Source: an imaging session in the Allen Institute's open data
# One film, several versions: a hidden setting in the visual cortex of a mouse that sat still

A mouse watched the same 81-second film twenty times and barely moved. Its primary visual cortex might have been expected to give one response, blurred by noise and fading with familiarity. Instead it gave a range of related responses, and slid back and forth along that range. A version could hold for a minute or more, give way abruptly, often as the animal moved, and come back much later. Two showings twenty minutes apart were as alike as two in a row. Which version the cortex was in mattered more than elapsed time, although most of the variation in single cells remained unexplained.

The likeliest cause is the position of the eye. That is an inference, because no gaze or pupil measurement was available. The session also shows a moment in the film that made the mouse twitch, a small group of cells that fluctuate together, and a sharp change in preference between two depths only 40 µm apart.

## The circuit and the experiment

Primary visual cortex holds a map of the retina, so a small patch of it sees a small part of the scene. Signals from the thalamus arrive mainly in layer 4 and pass up to layers 2 and 3. Above these lies layer 1, whose few neurons are inhibitory and sit among axons from distant brain areas.

This mouse, a six-month-old male, made the calcium indicator jGCaMP8s in excitatory and inhibitory neurons alike, tethered to ribosomes to concentrate it in cell bodies. A two-photon microscope followed 3,146 neurons in a column 400 µm wide, at eight depths from 40 to 320 µm, about 9.5 times a second. The two shallowest depths were dim, so the population results rest on the 2,830 cells at 120 µm and below.

The session was passive, with no task or reward. It lasted 76 minutes. Fifty-five films were shown once each, and the twenty showings of the repeated film filled 27 minutes in the middle. The films themselves were not available, so their content is unknown. The mouse was head-fixed on a wheel but moved forward faster than 2 cm/s for only 0.2% of the time (under 1% counting backward movement). It did make 304 twitches, brief movements after at least four seconds of rest that typically turned the wheel about 2 mm. Just over half were followed by more movement within six seconds.

## Nearly every cell followed the film

The basic response was the familiar one. Of all the cells, 96% repeated their activity across showings better than chance. A typical reliable cell spent only 3 of the 81 seconds above half its peak. Single cells were noisy, with a median correlation of 0.21 between showings. Together they were precise: one 0.3-second sample of the population identified the right moment, out of 270, in 86% of cases. A hundred random cells managed 56%.

There was little sign of a class of cells that ignored the film. The 133 cells with no detectable response all lay at 160 µm or shallower and were about a fifth as bright as the rest. In the brighter half of the population, 99.9% responded. The apparent non-responders were probably just hard to see, although wholly silent neurons may never have been detected.

## A slow, shared setting shaped the response

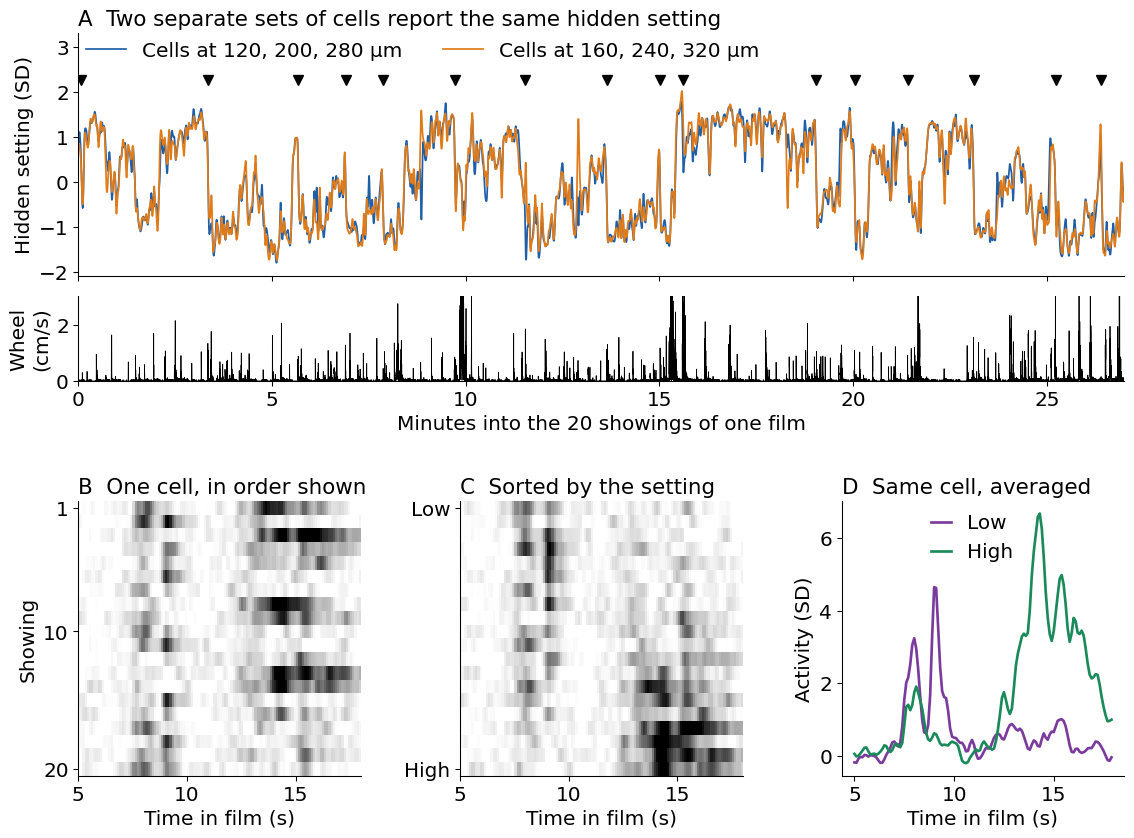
At any moment in the film, the twenty showings could be ordered along a leading axis according to which cells were active. Call a showing's position on that axis its setting. The setting belonged to the whole column. Two separate sets of cells, at interleaved depths, gave almost the same record of it (panel A; correlation 0.94, and about zero when each cell's showings were shuffled). Cells on opposite sides of the field agreed nearly as well, at 0.92.

The setting outlasted the scenes. Its correlation with itself was 0.58 after 10 seconds and 0.31 after 30 seconds, and it once stayed high for over three and a half minutes. Yet it could change within seconds. Of 16 large, abrupt drops (triangles), 15 came within a second of a wheel movement. About six would be expected from the same moments in other showings. With smaller drops included the share fell to about two thirds, still twice chance. Abrupt rises had no clear link to movement (5 of 12), and only one twitch in ten brought a large change.

For some cells the setting decided whether a response happened at all. The cell in panels B to D, chosen as a clear case, looks erratic when the showings are listed in order. Sorted by the setting, as read from other cells, it becomes orderly. It responded at 9 seconds when the setting was low and at 14 seconds when it was high. The strongest response of 24% of cells depended on the setting, against 1% expected by chance.

The effect was widespread but modest in the average cell. Knowing the setting improved the prediction of unseen showings in 90% of cells. It accounted for only 3.7% of the total variation between showings, a total that includes much measurement noise. Of the variation that cells shared, it held about a third, twice as much as the next axis.

## The setting acts like a shift of the image

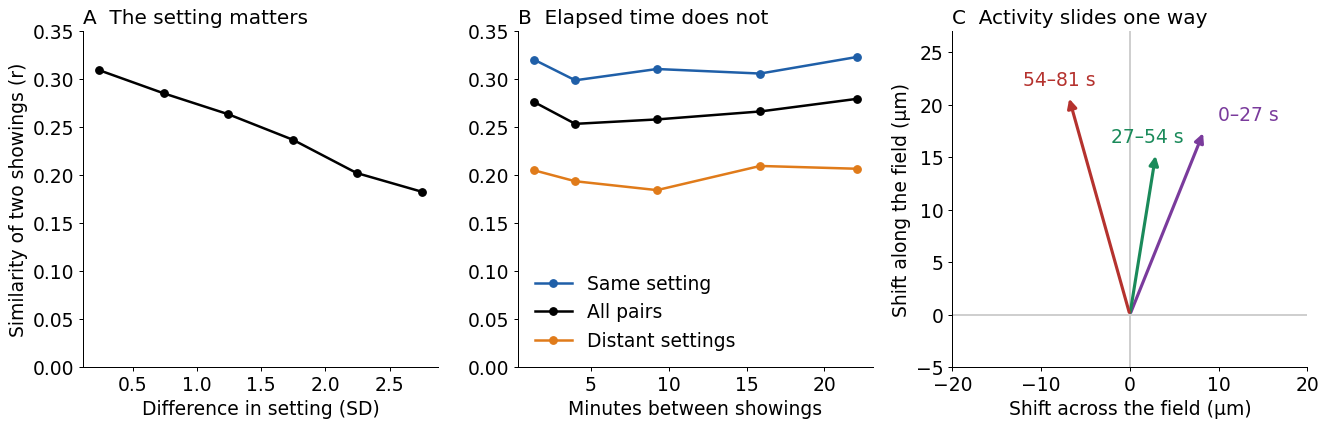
When two showings shared a setting, their population patterns at the same moment correlated at 0.31. When their settings were more than two standard deviations apart, the correlation fell to 0.20 (panel A). The same two values held when the mouse was still in both showings, so ongoing movement does not explain the difference.

Arousal is the obvious candidate, since it rises with movement and is known to scale visual responses. But a simple change of gain should push all of a cell's responses the same way. Among 335 cells with two separate responses that both depended on the setting, the two moved in the same direction in just 50%. A fixed gain for each cell explained 0.5% of the variation, a seventh as much as an effect that changed from scene to scene. A fixed brightening or dimming of each cell, as a change of focus would cause, explained 0.1%.

Two further observations suggest that the image was moving on the retina. First, the setting changed the timing of responses in a few passages, although at most moments timing agreed within 0.1 seconds. At high settings the population ran 0.3 to 0.4 seconds late around the 17th and 43rd seconds of the film and, less consistently, early around the 22nd. A displaced eye would do this, because a slowly moving edge would reach the cells' receptive fields sooner or later depending on its direction.

Second, the broad pattern of activity slid across the cortex. In the diffuse fluorescence between cell bodies, which pools many local neurons, the pattern moved about 18 µm between low and high settings. It moved in roughly the same direction in each third of the film (panel C). The cell bodies gave the same direction but a smaller, noisier estimate of about 5 µm. Both shifts exceeded all 250 controls with mismatched film times. The direction is firmer than the distance, which for the diffuse signal ran from about 7 to 30 µm as the pattern was viewed more coarsely. The slide accounted for only a few per cent of the change in that pattern.

Other work shows that head-fixed mice make rapid eye movements together with attempts to turn the head (Zahler and colleagues, eLife, 2021). A twitch could therefore accompany a jump of the eye to a new position, where it would stay for a while. Each cell would then see a slightly different part of the film. Arousal is not excluded, since it can alter pupil size and tuning as well as gain, and low settings went weakly with more movement (correlation 0.19). Gaze and arousal may well have changed together. Only a measurement of the eye could settle their shares.

## Twenty showings caused no detectable drift in the film response

Consecutive showings correlated at 0.28, and showings 13 to 26 minutes apart at 0.27 (panel B above). Responses did not fade either. In the last five showings they were 98% as large as in the first five, although overall activity crept up as the mouse grew more restless. Patterns from the first five showings identified moments in the last five with 85% accuracy, no worse than patterns from the five immediately before them (82%).

Responses to films are known to change over weeks, and separate responses of one cell can change independently (Xia and colleagues, Nature Communications, 2021). Those authors report that eye movements had limited influence in their data. In this session a similar independence appeared within minutes and was reversible, which argues against lasting changes at synapses as its cause here. If gaze is responsible, the cortex applied a stable transformation to a slightly unstable input. Half an hour says nothing about what happens over days.

## Twitches excited the column, and one scene provoked them

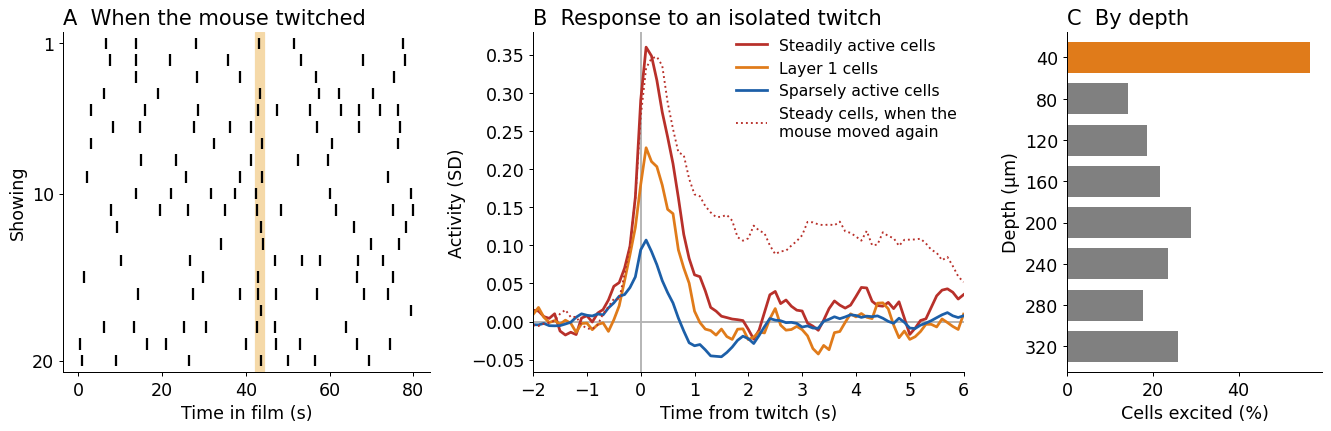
The twitches were not all spontaneous. In 14 of the 20 showings, one began between 42.2 and 44.2 seconds into the film (panel A). An average two-second window held three, and none of 5,000 shuffles produced such a cluster anywhere in the film. These twitches were tiny, typically 1 mm, and larger movements did not cluster there. The reaction did not habituate: it occurred in six of the first ten showings and eight of the last ten.

Screen light that leaked into the microscope shows that the picture turned very bright for one second and then darkened at 42 seconds, just before these twitches. Other equally bright passages provoked no such cluster, so the trigger may be something in the scene that followed. Part of what looks like a visual response at that moment probably reflects movement.

Across the whole session, twitches excited 21% of the cells below layer 1 and suppressed 2%, where chance would give 0.3% in all. Activity began rising a few tenths of a second before the wheel moved and peaked 0.1 seconds after it. In most cells it was over within a second, and average activity dipped slightly below baseline at 1.5 seconds (panel B, which shows twitches with no further movement after them). The same time course appeared during the films shown only once, so it does not depend on the provoking scene.

Fidgets are known to affect a large share of excitatory cells, similarly across cortical layers (Ramadan and colleagues, eNeuro, 2022). Here too the share was fairly even, at 14 to 29% from 80 to 320 µm. The early rise suggests an internal signal linked to preparing the movement. A movement of the face or eye that preceded the wheel could also produce it.

## Layer 1 was especially sensitive to twitches

Layer 1 was the exception to that even spread (panel C). At 40 µm, twitches excited 43 of 76 cells, or 57%. Among the brighter half of these cells the share was 68%, against 16% of equally bright cells just 40 µm deeper. These two groups followed the film equally weakly, each with a correlation of 0.06 between showings. Layer 1 thus stood out for an added movement signal.

Layer 1 interneurons are known to receive long-range input, and one major type inhibits the upper dendrites of pyramidal cells (Abs and colleagues, Neuron, 2018). A reasonable guess is that each twitch sends a brief wave of inhibition onto those dendrites, perhaps contributing to the later dip. This session shows only the activation.

These cells need more caution than the others. In 36% of frames they all vanished together, almost certainly because the dim image could not be held in register. That made them look strikingly synchronous. With those frames set aside, as in all the numbers here, the brightest layer 1 cells were only modestly more correlated than the brightest cells at other depths (0.12 against 0.03 to 0.09). Frames were lost half as often during twitches, which could bias the comparison, but 49% of the cells were still excited when only the clearest frames were counted.

## A small, steadily active group fluctuated together

Once the average response to the film is taken away, most pairs of cells were almost independent, with a mean correlation of 0.008. One minority was different. Among 1,698 cells with strong signals, 110, or about 6%, varied continuously instead of producing rare large bursts. They occurred at every depth from 120 to 320 µm and formed the tail of a continuum, with no clean gap from the rest.

These cells were recognised by their behaviour during the films shown once. During the repeated film, their fluctuations correlated at 0.094, against about 0.01 for sparsely active cells matched for depth and brightness. The correlation was nearly as high between cells at least 80 µm apart in depth (0.086), so it was not light spilling between neighbours. It fell to 0.052 when the mouse was still. Movement therefore supplied part of the shared signal, though not all of it.

Twitches excited 76% of the steady cells, against 31% of the matched cells. After an isolated twitch their activity was back at baseline within about 1.5 seconds. It stayed raised for several seconds only when the mouse moved again (panel B above). A typical steady cell also followed the fluctuations in the summed activity of the sparse cells more closely than a matched cell did (correlation 0.25 against 0.09).

This is how inhibitory interneurons are expected to behave. Many fire continuously and pool input from nearby excitatory cells, and their activity depends on behavioural state in ways that vary by subtype (Bugeon and colleagues, Nature, 2022). The steady cells may measure the column's total activity and return inhibition in proportion. Their identity is a guess, since no marker distinguished cell types here.

## Preference changed abruptly below 240 µm

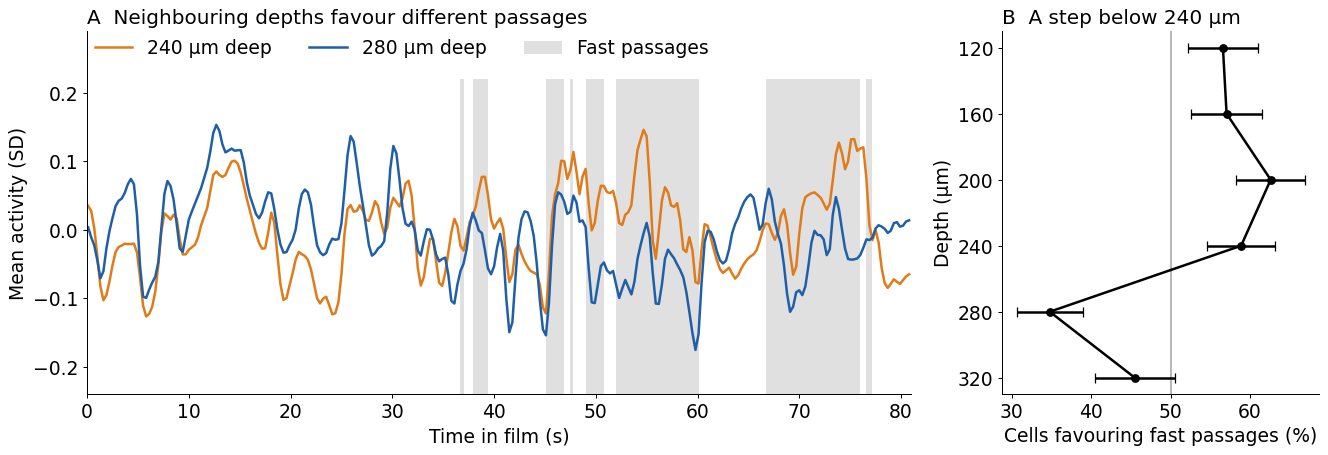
Neighbouring depths usually rose and fell together through the film, with correlations of 0.77 to 0.89 between their average responses. Between 240 and 280 µm the correlation dropped to 0.39 (panel A), or 0.5 to 0.6 if less of the surrounding fluorescence is discounted. Both depths responded reliably, and mixing their cells at random never gave less than 0.82. The same boundary appeared, more weakly, during the 49 minutes of other films: 0.62, against 0.75 to 0.79 for the other neighbours.

The two sides favoured different kinds of passage. Fast passages here are the third of the film in which the activity pattern of the shallower cells changed most quickly, and slow passages are the opposite third. At 200 and 240 µm, 63% and 59% of cells were more active in fast passages. At 280 µm only 35% were, and at 320 µm, 46% (panel B). The step held among cells with weak and strong signals alike. The advantage of the upper cells also followed the flicker of the leaked screen light (rank correlation 0.53), but not its brightness (0.00).

The step may mark the passage from layer 3 into layer 4. Cells with more direct thalamic input might keep responding to a slowly changing image, while those above respond more to change. This is tentative. The layers were not confirmed anatomically, and one quarter of the field at 240 µm already resembled the depth below. Nor was the column simply split in two: the trend partly reversed at 320 µm, and the response at 280 µm was more like that at 120 µm (0.62) than that at 240 µm. The fast passages also cluster in the second half of the film, so some other feature of those scenes could be responsible.

## What this mouse shows

These results come from one column in one animal on one day. In that column the response to a film held steady over half an hour, while at least two kinds of variation rode on top of it. One was brief, tied to twitches, and strongest in layer 1 and the steadily active cells. The other lasted tens of seconds and changed which cells answered each scene, as a small shift of gaze would. Even in a mouse that never really ran, showing the same film twice probably did not give the cortex the same input twice.

